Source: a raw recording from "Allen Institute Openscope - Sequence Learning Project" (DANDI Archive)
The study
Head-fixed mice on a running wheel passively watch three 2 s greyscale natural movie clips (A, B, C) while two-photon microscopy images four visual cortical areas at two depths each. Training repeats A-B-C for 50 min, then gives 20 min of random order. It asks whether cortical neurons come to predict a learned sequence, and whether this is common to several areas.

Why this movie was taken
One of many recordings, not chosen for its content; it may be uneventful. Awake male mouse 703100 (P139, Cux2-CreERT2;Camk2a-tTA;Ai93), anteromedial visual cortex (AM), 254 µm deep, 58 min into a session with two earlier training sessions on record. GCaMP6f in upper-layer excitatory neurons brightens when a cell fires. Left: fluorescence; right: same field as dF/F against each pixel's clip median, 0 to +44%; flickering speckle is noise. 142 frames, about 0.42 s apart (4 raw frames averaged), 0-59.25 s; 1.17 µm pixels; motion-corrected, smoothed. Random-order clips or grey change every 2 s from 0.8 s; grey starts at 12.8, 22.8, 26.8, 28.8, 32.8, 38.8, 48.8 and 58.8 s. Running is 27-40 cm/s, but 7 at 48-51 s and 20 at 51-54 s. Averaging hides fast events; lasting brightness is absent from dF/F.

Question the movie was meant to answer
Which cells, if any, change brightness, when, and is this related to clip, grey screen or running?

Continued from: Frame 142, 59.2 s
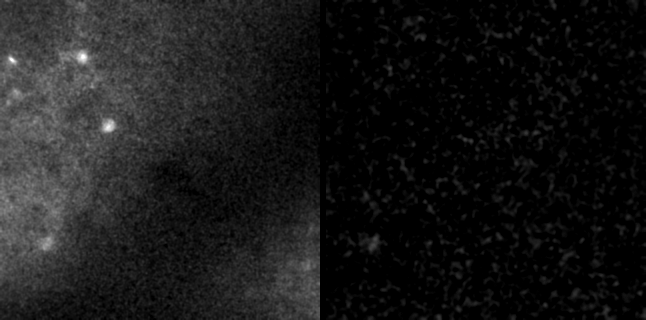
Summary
Upper-layer excitatory neurons in AM receive visual and other cortical and thalamic input, and GCaMP6f reports their spiking as calcium that rises quickly and then clears. Over this minute a small, changing set of cells fired in turn over a mostly quiet population, though isolated spikes would often go undetected. Several cells recurred. An edge cell beyond the dark band fired at 10.9 and 13.4 s, showed converging dendrites at 29.8-30.7 s and a bright soma at 31.1 s, and fired again at 47-50 s. Its neighbour, about 40 µm away and a separate neuron, fired at 5.0, 25.6, 32 and 49 s. A soma at the opposite edge lit up with its dendrites at 27.3 and 44.5 s. Several cells were recruited in succession around 11-13 s and 52 s, then activity waned by 59.2 s.

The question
Partly answered. One cell follows a clip: it rose about 0.6-1.2 s into six of nine presentations of C (peaks at 1.7, 3.4, 16.0, 25.6, 37.4 and 41.6 s) and in no A, B or grey slot, a preference that survives correction for all the cells and windows tested. It failed or was very weak at 6.8, 52.8 and 56.8 s. The brightest cells follow no one stimulus: the edge cell fires in B, grey and A, its neighbour around B, C, A and grey, and the opposite soma in grey, C, A and B. A hazy patch rises in several grey periods, 0.3-1.2 s in (23.5, 34.0 and 39.1 s), but also during clips and not after every grey onset, so a link to grey is only suggestive. The field brightens faintly after all six switches from grey to clip, more than between clips, as weak shared visual drive would do; two other recordings did not show this clearly. Fast running accompanies both near silence and strong firing, so it does not set the timing; the single slowdown overlaps grey. The edge cell fires just after both immediate repeats of B (10.8 and 46.8 s), which break the trained order, but two cases and its firing in grey leave this open to chance. Sequence prediction cannot be tested in one minute.

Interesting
1. At 29.8-30.7 s the edge cell's dendrites are bright without a rounded soma; at 10.9, 13.4, 31.1 and 47.9 s the soma at that junction is bright without them. A focus shift would explain the swap, but the rest of the field's fine texture and the steady bodies do not change, so partly independent dendritic calcium is a real possibility. Confidence is low. Fast volumetric imaging with a calcium-insensitive red fill would separate these.

2. The same hazy neuropil patch recurs at 8.8, 24.0, 34.0 and 39.1 s, with puncta returning at one distant site. They could be dendrites or axons sharing a local input. I am fairly sure that calcium rises and that the sites recur, but unsure that they share a source or are tied to grey. Many grey trials and an axon-targeted indicator would test this.

3. A few small bodies stay bright while neighbours fire and clear. They could be overexpressing or unhealthy cells, or autofluorescent material. Two rise by about a tenth and fade over one to two seconds (20.2 and 51.3 s), so those are probably living, occasionally active cells; the cause of their high baseline is unknown. Imaging near GCaMP's calcium-insensitive wavelength, then histology for nuclear filling and lipofuscin, would help.

